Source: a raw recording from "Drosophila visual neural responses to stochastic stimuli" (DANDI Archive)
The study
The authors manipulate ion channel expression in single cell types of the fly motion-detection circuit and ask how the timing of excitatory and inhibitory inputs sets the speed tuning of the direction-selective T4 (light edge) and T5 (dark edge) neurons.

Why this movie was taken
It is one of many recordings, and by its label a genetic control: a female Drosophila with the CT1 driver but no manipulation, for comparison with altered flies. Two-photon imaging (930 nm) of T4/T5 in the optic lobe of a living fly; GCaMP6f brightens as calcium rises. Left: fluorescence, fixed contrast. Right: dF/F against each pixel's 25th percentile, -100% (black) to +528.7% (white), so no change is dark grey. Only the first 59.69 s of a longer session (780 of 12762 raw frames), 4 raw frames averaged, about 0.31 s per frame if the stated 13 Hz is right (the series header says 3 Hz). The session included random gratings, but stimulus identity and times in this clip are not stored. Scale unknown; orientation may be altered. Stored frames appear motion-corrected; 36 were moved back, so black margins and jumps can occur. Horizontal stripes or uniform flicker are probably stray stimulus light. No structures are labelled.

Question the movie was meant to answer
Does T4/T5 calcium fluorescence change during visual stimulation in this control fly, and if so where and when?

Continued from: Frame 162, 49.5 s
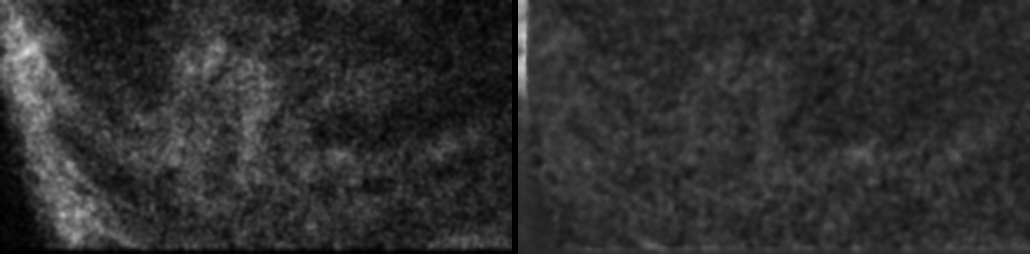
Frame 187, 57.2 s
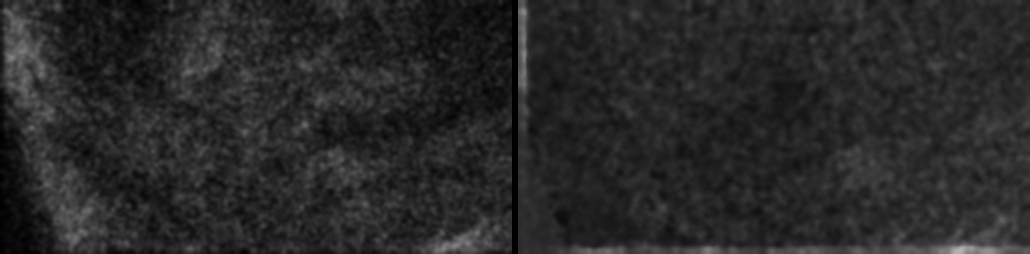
The T4/T5 tissue stays near, then slightly below, its usual fluorescence for most of this interval, a long quiet period after the wave. The curved band sinks from about +35% to about -20% dF/F and the inner neuropil to about -15%, while the inner arch dissolves until only part of one limb remains. The first part is probably calcium clearing. The later dip below the earlier quiet level could be a slow focal drift, a fall below usual resting calcium or some bleaching, and the frames do not separate them. A strip of raised dF/F along the lower margin shows that some misalignment remains.

One brief focus beyond the arch appears at 52.9 s, and a slender, slanting neurite beside it brightens in both measures at 53.2 to 53.5 s and is gone by 53.8 s. Because its surroundings were dimming, brief calcium entry is plausible, though it could have crossed focus.

By 57.2 s a diffuse far-side patch rises weakly, and a streak at the lower border brightens in both measures. A streak in that place also preceded the far-edge activity at 8.6 s, so this may be the start of a new response. The far-edge spot of 49.5 s did not persist.

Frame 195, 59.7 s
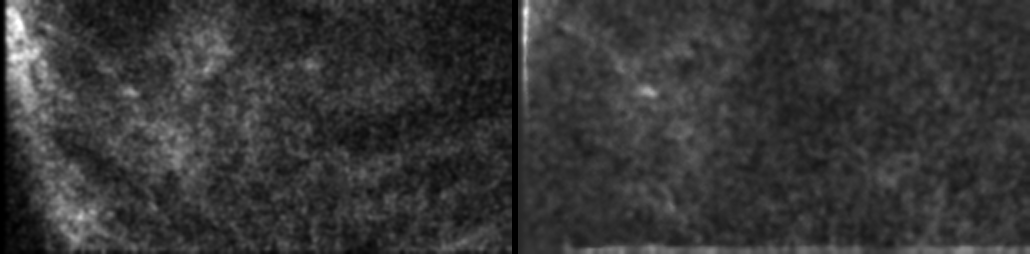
T4/T5 neurites are probably taking up calcium again in the same order as at 8.6 to 9.8 s. The lower-border streak brightens first, peaking by 57.8 s. A far-edge focus rises from 57.5 s, stays near +100% from 57.8 to 58.5 s and has fallen by about half at 58.8 s. A thin process running inward from the curved band to a small swelling is clear by 58.5 s in both fluorescence and dF/F. These sites match those of the earlier episode closely, so one stimulus repeated across the visual field is a better account than structures drifting into view by chance. Other control recordings also show activity near 58 s.

The swelling keeps its place and stays raised through 59.7 s as the process fades, so it may be a terminal or varicosity with longer-lasting calcium. The neurite was not evident in earlier quiet periods with a bright band, which favours activity.

The band climbs from about -20% to +65% in its upper stretch by 59.7 s and is still rising, probably as calcium builds in its cells, though a return toward the usual focal plane could contribute. The clip ends within this response, so its outcome is unknown, and the stimulus itself is not recorded.

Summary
T4 and T5 dendrites compare excitatory and inhibitory inputs from neighbouring points, and their axons carry direction signals to layers of the lobula plate. In this control fly CT1 was not manipulated, so its inhibition should be intact. GCaMP6f reports the resulting calcium, more slowly than voltage.

The neuropil was near rest at about 2.5 to 8 s, 30 to 32 s and 51 to 57 s. Between these periods, waves of calcium activity crossed it. Two moved away from the curved band (11.4 to 13.2 s and 23.1 to 24.9 s) and two toward it (32.3 to 34.2 s and 44.9 to 46.5 s). Local dF/F reached about 400 to 500%. At 8.6 to 9.8 s and again at 57.2 to 59.7 s, a border streak, a far-edge site and a neurite near the band lit up in the same order. After the waves at 12 and 33 s, a few fixed sites stayed raised for about 8 to 10 s; after those at 24 and 46 s, the tissue decayed to rest. The band and broad inner neuropil rose with or just after each wave and fell to about half in roughly 1 to 2 s, probably as calcium in many cells. The brain was clearly displaced at 10.2 to 11.4 s and 34.5 to 36.3 s, which makes signals near the margins unreliable then.

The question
Yes, very probably. Fluorescence and dF/F change strongly and locally, and the travelling waves cannot be explained by sideways movement because the band held its place. The sites lie in the inner neuropil and along two parallel strips leading to the far edge. The band also responds, later and more broadly. Three other control flies in this dataset show bursts of activity at nearly the same times (correlation of event strength with this fly 0.77 to 0.80). In all three, activity moved the same way across the image near 12, 33 and 46 s. One of them has no corrected displacements. Shared timing across flies points to the stimulus schedule. What was shown is not stored, so contrast, speed and direction cannot be assigned, and a control cannot show an effect of CT1.

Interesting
1. Outward waves were stronger in one strip (mean peak rise about 290% against 60% at 12 s, and 85% against 35% at 24 s) and inward waves in the other (about 220% against 90% at 33 s, and 100% against 75% at 46 s). This would suit neighbouring lobula plate layers, which prefer opposite directions [PMC5582866]. Confidence is high for the travel, moderate for the strip difference, low for the layer identity. Stimulus logs and gratings in both directions would test it.

2. The band rose by about 80 to 200% after each full wave while its fine pattern stayed unchanged (correlation with quiet periods about 0.9 at two peaks), and at 33.8 to 34.8 s its two ends rose one after the other. Dark gaps with bright outlines suggest cell bodies with indicator-poor nuclei, so this may be somatic calcium following activity in the neurites. Confidence is moderate for calcium, low for cell bodies. A calcium-independent red reference and a nuclear marker would test this.

3. A thin process with a swelling near the band appeared around 9.2 to 10.8, 44.0 and 58.5 to 59.7 s. The first and last belonged to nearly identical sequences of sites (pattern correlation 0.82), so it may be one neurite driven by a repeated stimulus, with calcium lasting longer in the swelling. Confidence is moderate. Repeated trials and sparse labelling would test its identity and calcium decay.

